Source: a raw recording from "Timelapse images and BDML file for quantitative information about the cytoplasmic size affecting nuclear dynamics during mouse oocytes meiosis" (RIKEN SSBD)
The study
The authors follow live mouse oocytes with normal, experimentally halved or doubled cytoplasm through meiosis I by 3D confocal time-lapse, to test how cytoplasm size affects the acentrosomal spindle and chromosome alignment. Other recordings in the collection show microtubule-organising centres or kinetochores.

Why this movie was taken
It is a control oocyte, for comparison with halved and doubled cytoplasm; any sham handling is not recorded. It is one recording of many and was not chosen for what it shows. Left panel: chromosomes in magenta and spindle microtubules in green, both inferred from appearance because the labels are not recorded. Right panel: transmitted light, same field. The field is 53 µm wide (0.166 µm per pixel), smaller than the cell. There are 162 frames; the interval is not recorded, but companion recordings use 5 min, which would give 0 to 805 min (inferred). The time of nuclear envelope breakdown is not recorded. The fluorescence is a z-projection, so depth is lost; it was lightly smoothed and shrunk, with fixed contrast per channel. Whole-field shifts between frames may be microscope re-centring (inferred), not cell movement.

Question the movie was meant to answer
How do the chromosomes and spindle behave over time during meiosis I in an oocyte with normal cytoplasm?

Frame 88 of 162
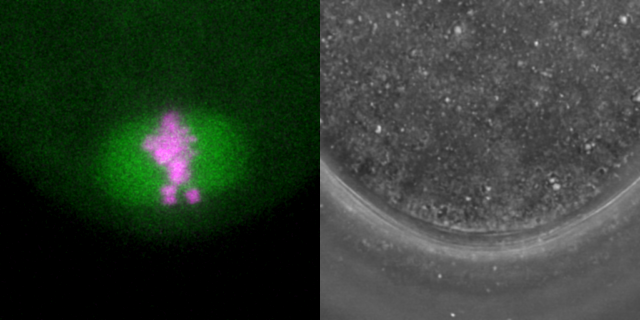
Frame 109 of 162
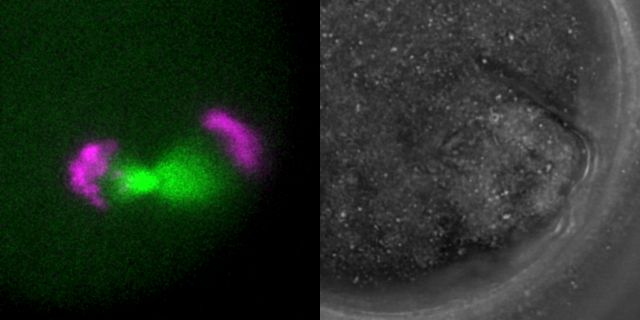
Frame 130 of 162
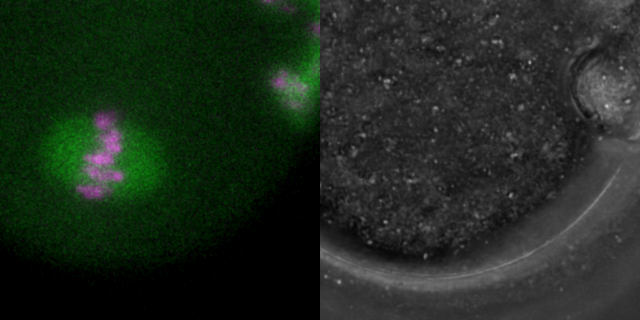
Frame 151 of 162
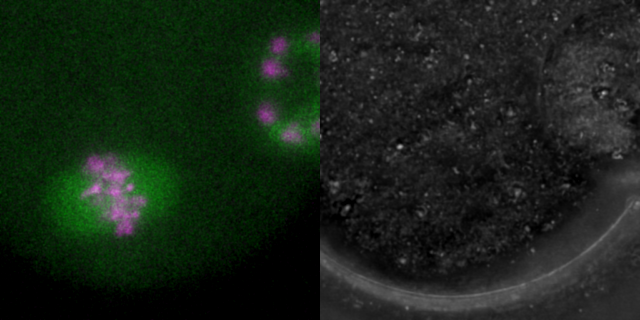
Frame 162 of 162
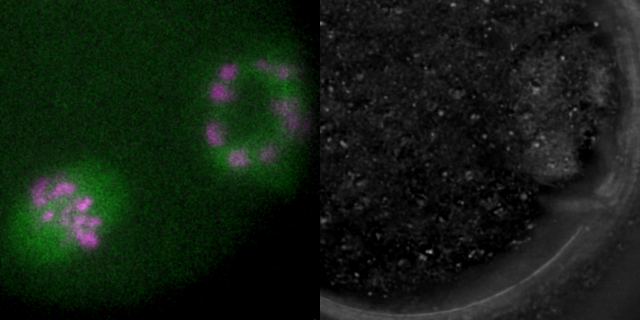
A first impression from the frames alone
The polar body's chromatin clusters hold one fixed pattern around a hollow microtubule ring for over two hours. Seen: the same pattern on the egg-facing side, two close clusters and one or two farther along, can be followed from frame 134 through 143, 148 and 157 to 162. The clusters stay on the rim of a microtubule ring with a dark centre, about 15 µm across at frame 162. Over the same period the egg's chromosomes repeatedly rearrange. Inference: the two compartments came from one spindle, yet the polar body seems stuck near the stage of chromosomes on a ball's surface, with little force moving them. About nine clusters for an expected 20 dyads would mean several dyads per cluster. The hollow could be an organelle, a vacuole or the inside of a microtubule shell. A second control's scattered polar body chromosomes make a one-off less likely, but whether its pattern is also frozen is unknown.

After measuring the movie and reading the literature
Polar body chromosomes keep their neighbours in one egg
In one control mouse egg, nine clusters of chromosomes cast off into the first polar body kept the same neighbours around a dim-centred microtubule ring; the flat image of that pattern changed at first and then stayed nearly still, and part of the early change may only be tilting.

The tests that would settle this cannot be run here: the data are flat projections, no membrane or cell-cycle marker is shown, and the only other control ends too early. The one test of true deformation came out partly against it.

When the egg divides in meiosis I, half the chromosomes leave in the first polar body. The first reader saw their clusters hold one fixed pattern around a hollow microtubule ring for over two hours, and inferred a polar body stuck at a chromosomes-on-a-ball stage.

In this one polar body the ring and the neighbour order are real. Nine clusters can be followed from frame 136 to 162 in unchanged order on a ring about 15 µm across; a second, forward tracker agrees on 195 of 197 labels. The middle is dimmer than the rim in green but brighter than egg cytoplasm.

The projected pattern is not fixed throughout. The gap facing the egg narrows from 11.3 to 7.2 µm, and misfit after flat rigid alignment grows from 0.40 µm between neighbouring frames to 1.83 µm across 26. Most change is over by frames 143-148, leaving near-stillness for 14-19 frames, 70-95 minutes if the inferred interval is right. But projection could produce much of the early change: a rigid three-dimensional pattern that merely tilts cuts the overall misfit from 0.70 to 0.42 µm, mostly with tilts near 10 degrees. Early frames still fit worse (0.56 against 0.36), so some real closing is likely but unproved. The reader's fixed pattern may be nearer the truth in 3D than in the image.

Earlier, the anaphase plate breaks up along a bent green band in a flattened, two-lobed polar body. My preferred reading (0.4) is that this layout is inherited and held by the band in a squeezed cell. Who shapes or holds what is inference. A prometaphase-like stall (0.25) and an object or egg bulge in the middle (0.2) remain open.

Of 1 other movie, 0 repeat the ring. That polar body is a free sphere filled with green, with chromosomes still rearranging, but at matched early stages the two change equally fast, so it neither supports nor refutes late stillness. The contrast with the egg is weak too: its plate turns by about 40 degrees, but long-lag image correlation is the same in both.

The record does not discuss polar bodies and the source paper was not found. The nearest opened paper, PMC4418673, concerns egg chromatin after extrusion; the passages read do not track polar body chromosomes. Several polar bodies, squeezed and free, followed in 3D for equal times with a membrane label, would test this.

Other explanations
1. The reader's version: PB stalled at a prometaphase-like 'chromosomes on a ball' stage. FOR: condensed clusters at the rim of a microtubule mass, no plate by frame 162, late stillness; a rigid 3D pattern with about 10 µm depth fits fairly well, so a three-dimensional shell is not excluded. AGAINST: it comes from an open arc; nine points on a sphere's surface leave a middle this empty in 8% of simulations, suggestive only. No cell-cycle marker. Probability 0.25.
2. Hollow is an organelle, vacuole or egg bulge with chromosomes pushed round it. FOR: dim centre, horseshoe open to the egg side. AGAINST: granular cytoplasm, no clear vacuole in transmitted light. Egg cytoplasm within, above or below the ring is not excluded. Probability 0.2.
3. Bipolar spindle seen end-on. AGAINST: it should be green in the middle, and a 15 µm ring is wider than the egg's plate. Probability 0.05.
4. Dying or inert PB. FOR: late stillness; PB/egg red falls 0.82 to 0.65 (frames 136, 162). AGAINST: green band persists. The red fall may be depth or field loss. Probability 0.1.

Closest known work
Nearest opened: PMC4418673, on mouse egg chromatin after PB extrusion. Same: the stage after PB extrusion, with DNA in the PB noted. Differs: mostly fixed, drug-treated oocytes, about egg nuclei when Cdk1 is low; the passages read do not track PB chromosomes. Left as new: the neighbour order and late stillness of PB clusters in one living control.
PMC6168559 (opened by word search): Cdk1 loss and PB protrusion just before this stage; no match for chromosomes in the PB.
PMC7253481 (opened by word search): same oocyte system, authors include Kyogoku and Kitajima; no text on PB chromosome layout matched.
PMC3179692 (opened by word search): forces of PB extrusion; no match.
PMC12800424 (not opened, abstract only): cell size and ploidy in embryos.
Searches matched titles and abstracts only, so this is weak evidence of absence.

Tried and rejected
My first reading, that the pattern truly curls shut, was narrowed after a 3D rigid-tilt fit removed about 64% of the squared misfit. Image correlation to contrast PB and egg was uninformative, since a compact plate correlates well with itself. The first PB comparison between movies (0.96/0.92/0.86 against 0.78/0.63/0.63) compared different stages; stage matching removed the difference. Drift, in-plane rotation and uniform shrinkage do not explain the projected change. Dyads per cluster by intensity was not pursued: projection type unknown, depth lost. Could not be run: real 3D positions, membrane label, cell-cycle marker, a longer second control.

